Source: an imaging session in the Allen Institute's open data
# As the pupil narrows, visual cortex loses a still image but answers when it is taken away

This mouse was meant to run. Its wheel drove a pattern of stripes, and the experiment was built to ask what visual cortex does when that link breaks. Instead the mouse sat still, and for 26 minutes it faced stripes that hardly moved, while its pupil swung between wide and narrow.

That accident exposed something that brief stimuli cannot. Neurons in primary visual cortex (V1) reported the position of the standing stripes for tens of seconds at a time. When the pupil narrowed, the report faded almost to nothing. Yet if the screen then went grey for a third of a second, the cells that preferred the opposite arrangement of light and dark fired strongly. The cortex produced a negative of an image it had nearly stopped signalling. The session also held a second surprise: rare, very large bursts that swept through the shallowest cells and skipped the middle of V1.

## The circuit and the experiment

V1 receives the retinal image through the thalamus, chiefly in its middle layer, and passes it to higher areas such as the lateromedial area (LM). Its upper layers talk mainly to other cortex, and its deep layers also send output to the rest of the brain. The surface layer receives long-range input, much of it not visual.

Two-photon imaging followed 1,883 cell bodies, 1,026 in V1 and 857 in LM, for 72 minutes in one five-month-old female mouse. Excitatory and inhibitory neurons both carried a fast calcium indicator, jGCaMP8s, and cannot be told apart here. Each area was sampled at four depths, about 9.5 times a second. "Upper" means 33–198 µm, "middle" 282–326 µm and "deep" 374–410 µm. These probably correspond to layers 1–3, roughly layer 4, and upper layer 5, but depth is the only evidence. Activity is given as the percentage change in fluorescence, ΔF/F.

There was no task. The wheel-driven grating was interrupted 140 times, for 0.35 s, by a halt, a grey blank, or a drifting grating rotated by 45° or 90°. Other blocks showed brief gratings, a replay of moving stripes, a noise film and small patches. The mouse ran for only 52 seconds in all, in shuffles of a few seconds at most, and the wheel-driven stripes moved at less than 1° per second for 96% of their block.

The cells were in good working order. Of all cells, 69% distinguished grating directions, against 1% with shuffled labels, and responses were half grown within 0.2 s. Middle cells repeated their response to the film best, with median correlations of 0.39 in V1 and 0.52 in LM, against 0.19 and 0.27 for the shallowest cells. Both areas viewed overlapping regions near the centre of the screen.

## V1 holds a still image, until the pupil narrows

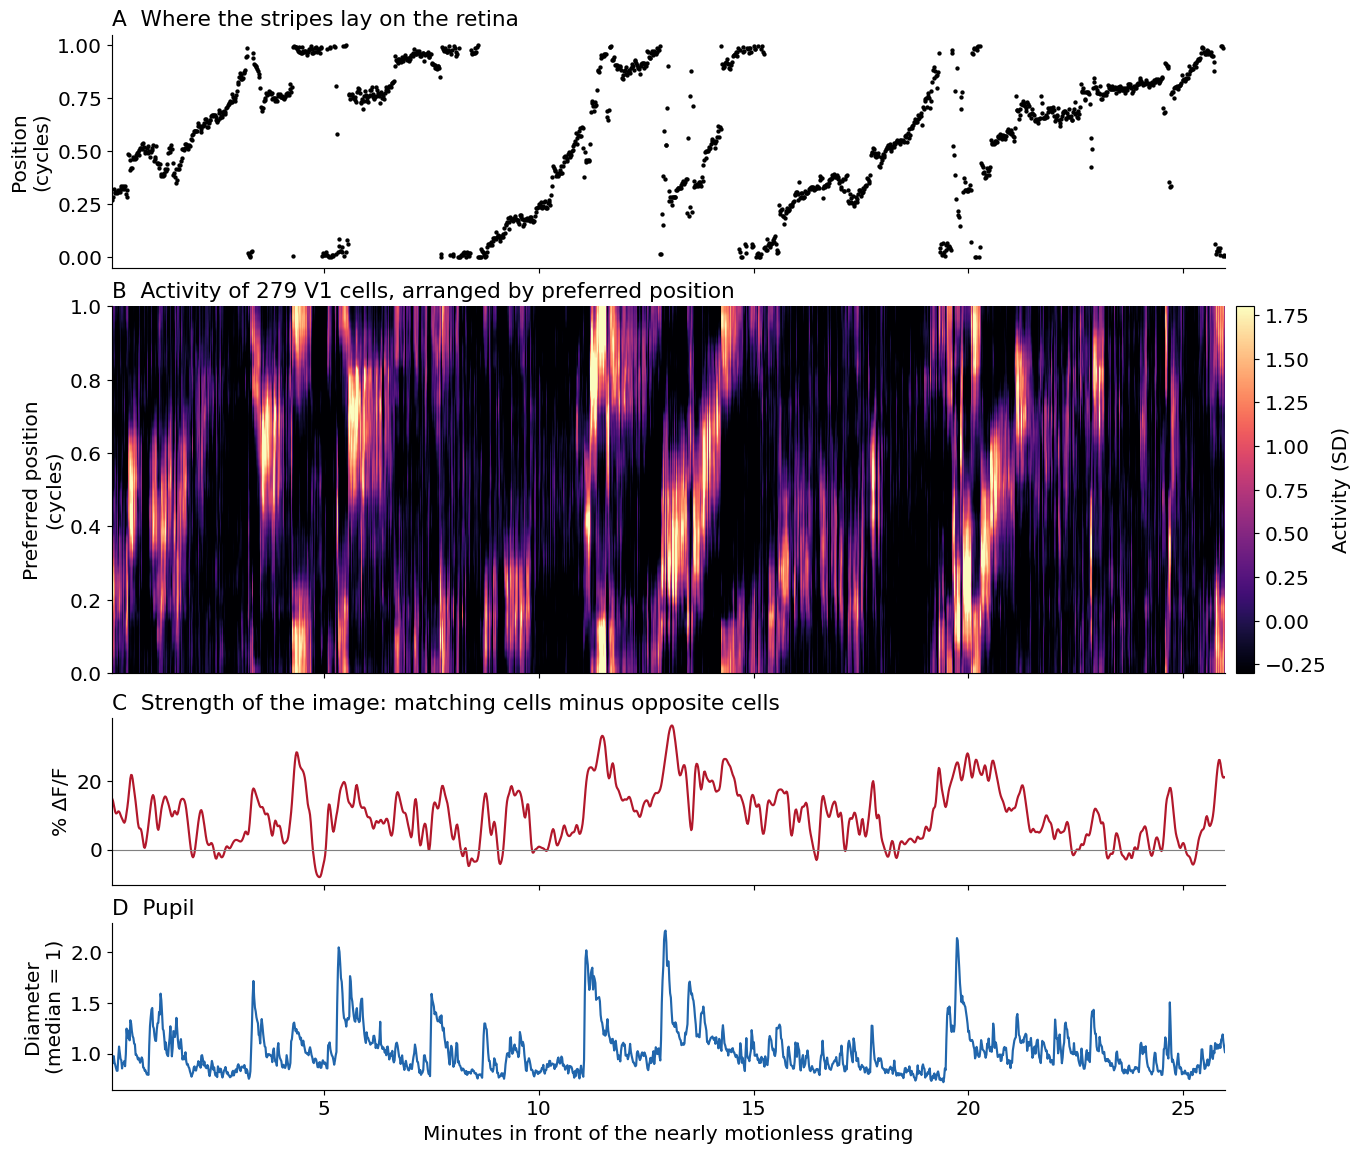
The stripes, which repeated every 25° of visual angle, crept across the retina and occasionally jumped when the wheel or the eye moved. A patch of activity moved through the V1 population in step with them (panels A and B). Stripe position explained more than 5% of the second-to-second variation in 27% of V1 cells, after allowing for arousal and chance. These position cells made up 46% of the middle of V1, about 21% at the depths just above and below, and 1% at the surface. In LM they were only 4%.

On stretches of time not used to learn the cells' preferences, V1 activity located the stripes with a median error of 2.1°, where guessing gives about 6°. LM still managed 2.8°, so it carried the information in a more dilute form. The code was tied to the retina: ignoring eye position doubled V1's error. Position cells were common among cells tuned to the orientation of the standing stripes (60%) and scarcer among those tuned at right angles (18%).

These are probably simple cells, whose receptive fields have separate light-preferring and dark-preferring zones fed by the thalamus. Their scarcity in LM fits the textbook idea that later stages pool over position. What stands out is their persistence. With a wide pupil, V1 still located the stripes to 1.5° after they had stayed within an eighth of a cycle for more than 30 s.

The strength of this image, however, depended on the animal's state (panels C and D). Call the cells whose preferred position matched the stripes "matching", and those preferring light and dark reversed "opposite". In the third of the time when the pupil was widest, matching cells exceeded opposite cells by 16% ΔF/F. In the narrowest third, the gap was 2.7%.

Part of that difference arose because a wide pupil often came just after the image had shifted, but time and state both contributed. With a wide pupil, the gap fell from 20% ΔF/F in the first ten seconds after a shift to 11% after half a minute. With a small pupil it fell from 9% to under 1%. Eyelid opening, measurable eye jitter and wheel movement explained little further. The effect was present in the uncorrected fluorescence of the cell bodies, and was more than ten times weaker in the tissue around them.

The cortex had not simply stopped seeing. In other blocks, the same cells preferred their best brief drifting grating over the perpendicular one by 17% ΔF/F with a small pupil and 14% with a wide one. V1 identified which of 14 directions had been shown on all 380 small-pupil trials, and on 97% of wide-pupil trials. With a small pupil, V1 lost its response to what stayed the same and kept its response to what changed.

The mouse may have been drowsy. Head-fixed mice are known to doze during imaging (Turner and colleagues, 2020), although without an EEG this is an inference from the pupil and the stillness. A plausible mechanism is the thalamus, whose relay cells pass steady signals when aroused and favour sudden changes when not. That is a guess. A narrow pupil also admits less light, and eye movements too fine for the camera could refresh the image in an alert animal.

## A blank screen evokes the negative

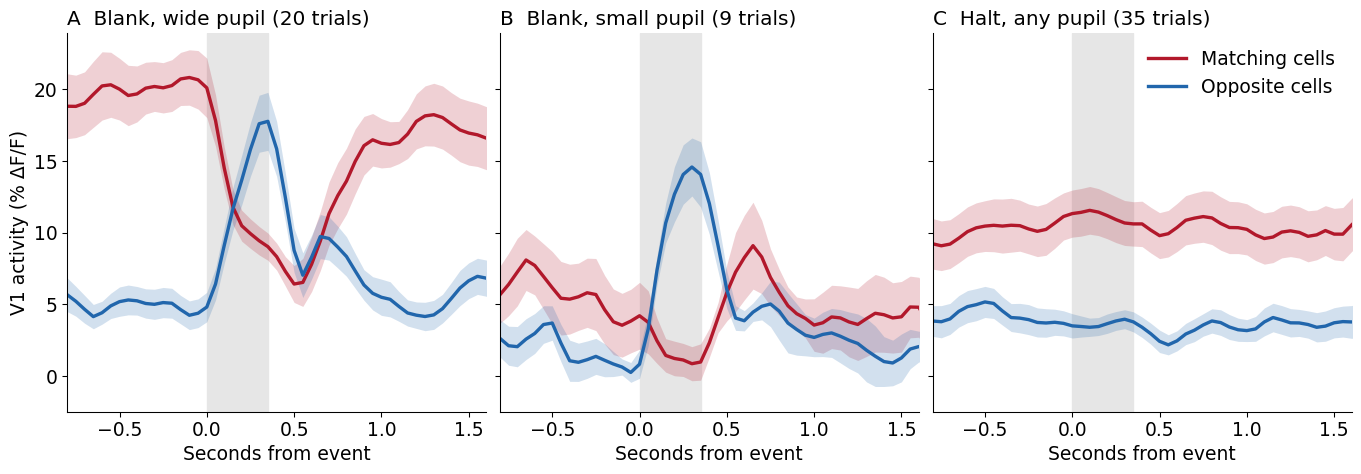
When grey replaced the standing stripes, the two groups of V1 cells swapped places within about 0.15 s. Across all blanks, matching cells fell from 15% to 7% ΔF/F, and opposite cells rose from 4% to 15%. Opposite cells led during 29 of the 35 blanks, having led just before only 8 of them. Which cells fired thus depended on where the stripes had been lying, and none of 2,000 shuffles of stripe position gave as strong a reversal. The few position cells in LM reversed too.

What mattered was the removal of the stripes, whatever replaced them. A halt, which left them in place, changed nothing (panel C). The rotated gratings put opposite cells in the lead on 63 of 70 occasions and drove them to 13% ΔF/F, although these cells reached only about 4% when the same gratings appeared from grey.

The reversal did not need a strong image beforehand. On the nine blanks that arrived with a small pupil, matching cells were barely active. Opposite cells nevertheless rose from 1% to 13% ΔF/F and led on all nine (panel B). That rise was as large as with a wide pupil, where they went from 5% to 15% (panel A). Some stage of the pathway still held an imprint of the stripes while V1 was hardly expressing them.

People experience something similar: a steadily fixated pattern fades, and leaves a negative afterimage when removed. Both effects have been linked to adaptation in retinal ganglion cells (Bachy and Zaidi, 2014). The likely account here is the same. Retina that lay under a dark stripe experiences grey as a brightening, and retina under a bright stripe experiences it as a darkening. The blank would therefore reach cortex as a reversed grating. The session cannot locate the adaptation, separate a lasting afterimage from a brief response to that local change, or say what the mouse perceived.

## The "mismatches" were visual events

Only 2 of the 140 interruptions arrived during running, so this session cannot test whether cortex compares movement with its visual consequences. Halting an already stationary grating excited 1.0% of cells, the chance level.

The 45° and 90° rotations excited 19% and 22% of cells, largely those that preferred these gratings anyway. The pattern across cells correlated at about 0.8 with the response to the same grating in an ordinary block. Preferring cells responded roughly 20–35% more strongly than in that block, but showed a similar excess during the replay, which the wheel did not control. Rarity or release from adaptation could explain that extra response. Muzzu and Saleem (2021) likewise argued that ordinary feature selectivity can produce apparent mismatch signals.

Blanks excited 18% of cells on average, which could be read as a signal that something expected was missing. Yet these cells barely responded (0.8% ΔF/F, eight trials) when a blank interrupted moving stripes, which should leave little imprint on the retina. How much of their response is the negative image remains unclear. Position cells were hardly more common among blank-excited V1 cells (32%) than among the rest (28%), and blanks excited more of LM (21%) than of V1 (16%).

## Rare bursts seize the surface and skip the middle of V1

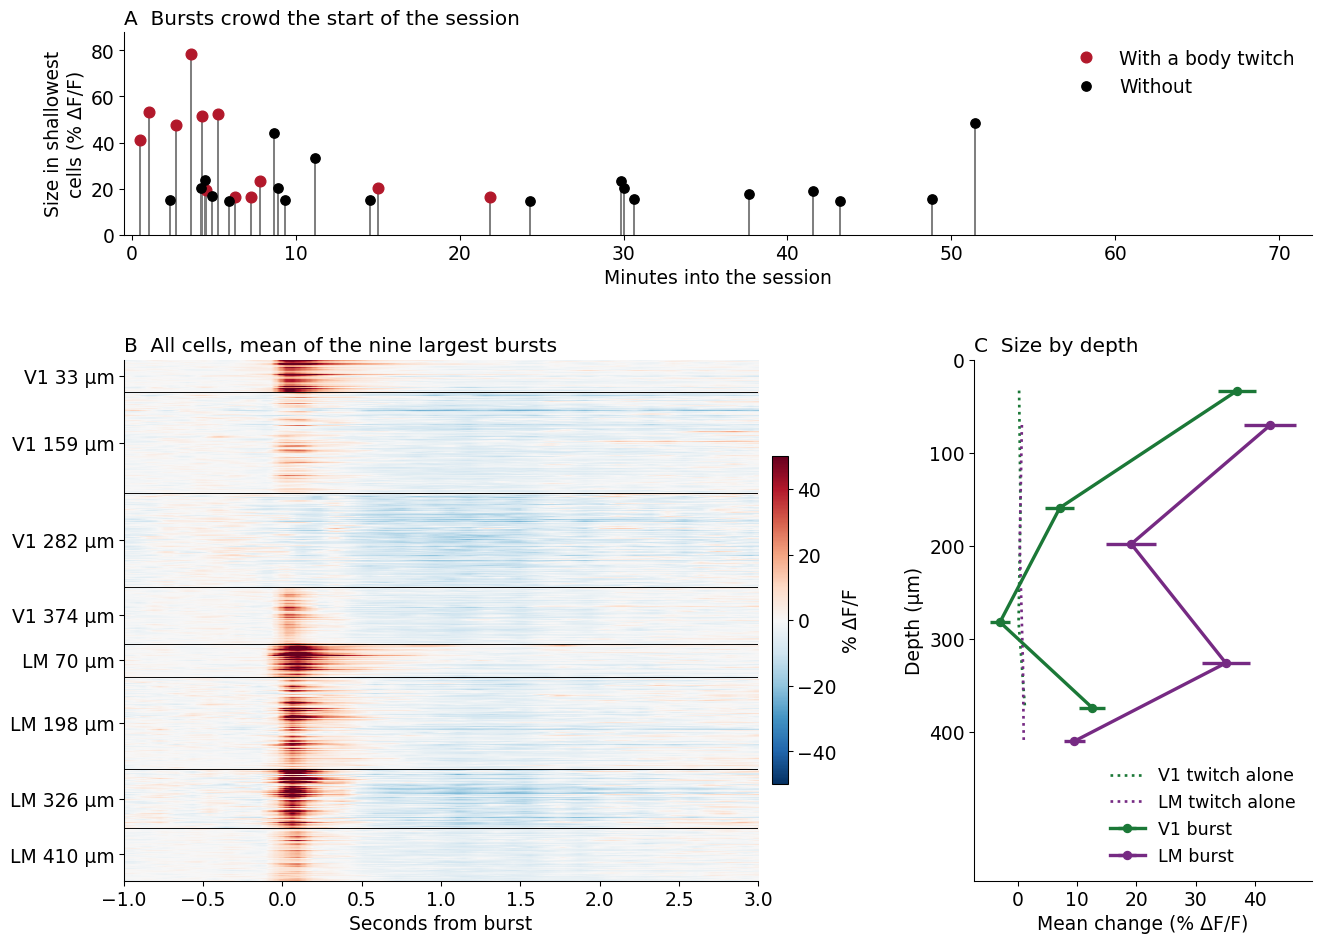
On 31 occasions, mean activity in the shallowest cells of the two areas jumped by more than five standard deviations. Nine of these bursts were much larger than the rest. They lasted about 0.2 s at half height and recruited 13–38% of all cells, where 1% is expected by chance.

Their anatomy was very different from that of a visual response. The large bursts recruited about 60% of the shallowest V1 cells and 51% of the shallowest LM cells. In the middle of V1, the depth richest in position cells, they recruited under 1%. The middle of LM did take part, with a mean rise of 35% ΔF/F, about as large as at the surface of V1. Largely the same cells responded each time, with a median correlation of 0.68 between bursts. Afterwards the whole circuit went quiet, including the cells that had been skipped. Activity in 94% of cells fell below baseline, reached its lowest after 1.1 s and had mostly recovered by 2.6 s.

Bursts tended to arise when the pupil was small, and were not locked to the gratings. Nineteen fell in the first 12 minutes. The opening grating block held 13, while its repeat half an hour later held one. Twelve bursts coincided with a twitch of the wheel, where chance predicts about one. The first six large bursts each came with a twitch and a pupil dilation of 37–112%.

Movement of the brain is an unlikely explanation. The last three large bursts came with no twitch, yet engaged the same cells (correlation 0.89). Another 127 twitches recruited only 1.4% of cells. And the bursts decayed like calcium signals and dimmed almost no cells at their peak, whereas displaced tissue should dim some cells as it brightens others.

The best guess is a startle-like input from outside the visual pathway, arriving partly through layer 1 and followed by widespread inhibition. Loud sound onsets are known to reach V1, gated by layer 1 interneurons, although they suppressed its population only in darkness and boosted responses to visual stimuli (Deneux and colleagues, 2019). The waning twitches would then be habituation, but no sound recording was available. The serious alternative is epileptiform activity, which occurs in some mice engineered to express calcium indicators (Steinmetz and colleagues, 2017). Those events recurred more than ten times as often, usually spared visual cortex and had no obvious behavioural sign. The fit is poor, but only an electrical recording could exclude it.

## Arousal lifts the deeper cells while the upper cells first dip

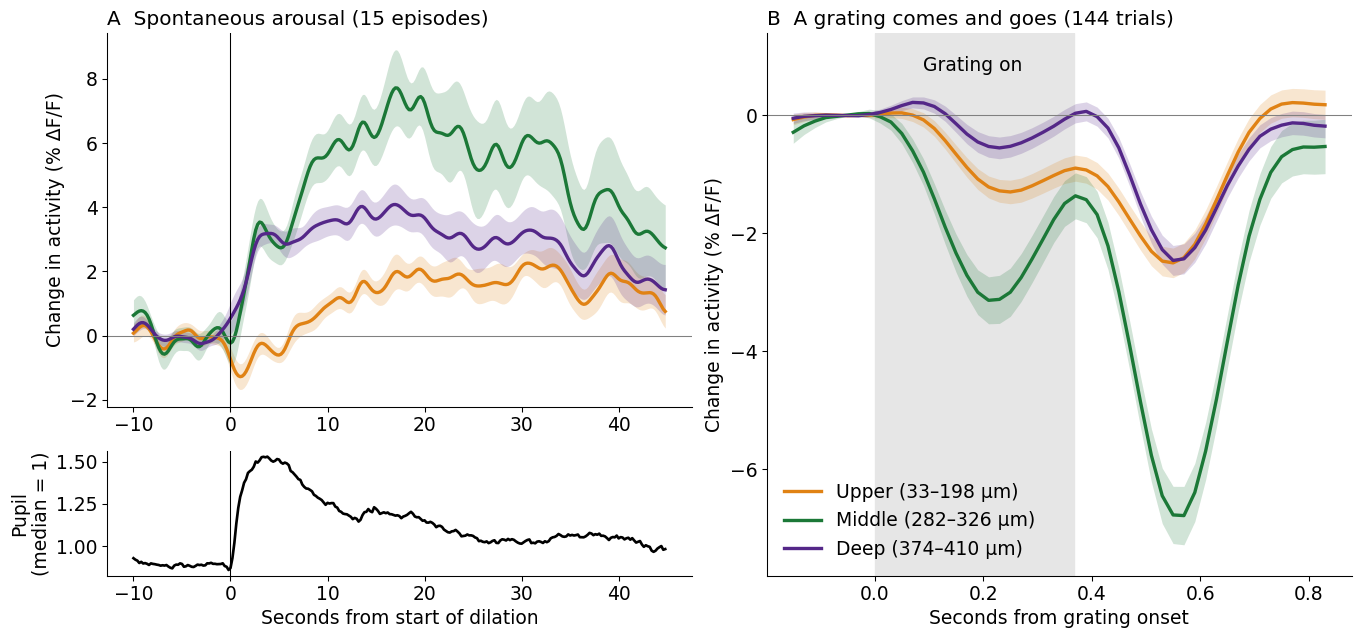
Fifteen abrupt pupil dilations, well away from any burst, showed how the circuit responds when the mouse stirs (panel A). In the first four seconds, 23% of deep cells became more active and 8% less. Upper cells did the reverse: 5% rose and 19% fell. Deep activity changed more positively than upper activity in all 15 episodes. Mean activity at middle depth rose as much as deep activity in those first seconds, then kept climbing to about 7% ΔF/F while deep activity levelled off. By 12–25 s, with the pupil already shrinking, about 60% of deep cells and roughly a third of upper cells were above baseline, and almost none were below it.

Across the first 57 minutes, deep activity best matched the pupil with a delay of 2 s, middle activity with 8 s, and upper activity with 13–17 s. These broad optima describe how slowly activity built up, since every depth began to change within about two seconds. The order was the same in V1 and LM and in both halves of that period. The early split between depths survived dropping the episodes that included running, but nearly every dilation came with at least a twitch of the wheel, so arousal and movement cannot be separated. Depths imaged at the same instant moved in opposite directions, which argues against a general change in brightness, though blood flow may contribute to the slow part.

The little running there was leaned the same way. Over 11 bouts, compared with nearby still periods with a wide pupil, 8% of cells were more active and 8% less. Among deep cells, increases outnumbered decreases about four to one.

One candidate mechanism is that arousal first excites deep neurons, which then hold the upper layers down. Layer 5 can suppress superficial layers in auditory cortex (Onodera and Kato, 2022). Direct recruitment of superficial interneurons would serve equally well.

Depth also mattered more than area for which cells fluctuated together. In front of the still grating, slow activity correlated on average at 0.83 between matching depths of V1 and LM, and at 0.67 between different depths of one area. Deep V1 correlated at about 0.9 with both deep LM and the middle of V1, but at only 0.36 with the surface directly above it. Sideways distance mattered little. Trial-to-trial correlations between pairs of cells fell from 0.12 for immediate neighbours to about 0.08 at 300–500 µm, and similarity of direction tuning was near zero beyond 25 µm. This suggests a broad modulation that changes gradually with depth, laid over finely intermingled visual preferences.

## The end of a grating briefly quiets the circuit

A repeated full-screen grating excited 14% of cells and suppressed 37%, so its net effect was to lower activity. Its removal lowered activity further (panel B above). At all eight imaging sites, activity reached a trough 0.17–0.19 s after the grating ended and recovered by about 0.4 s. At the trough, 46% of cells were below their pre-stimulus level and 5% above it. The drop was 6.4% ΔF/F at middle depth and 2.3% in upper and deep cells, although the signals of middle cells fluctuated about twice as much in general.

This was more than the decay of a response, because cells that had ignored the grating dipped too. The dip followed brief stationary gratings as well as drifting ones, occurred with wide and small pupils, and was absent when a scheduled grating was left out. It also followed the return of the standing stripes after a blank, as though the negative image were itself a stimulus that had just ended.

A calcium signal that falls this quickly suggests that many cells fire steadily on a grey screen and then pause together. Inhibition that outlasts excitation could cause such a pause. So could a brief lull in thalamic input.

## What to take from one mouse

In this animal, a quiet V1 did not mean that the stimulus had left no trace. The steady response to an unchanging scene persisted with a wide pupil and all but vanished with a small one, while responses to change stayed strong, including the change produced by removing the scene. The signals themselves are measured; their origins in retina, thalamus and layer 1 are proposals. The most direct test would be to record the thalamus while a still image fades from V1, and see whether the image is lost before it reaches cortex.

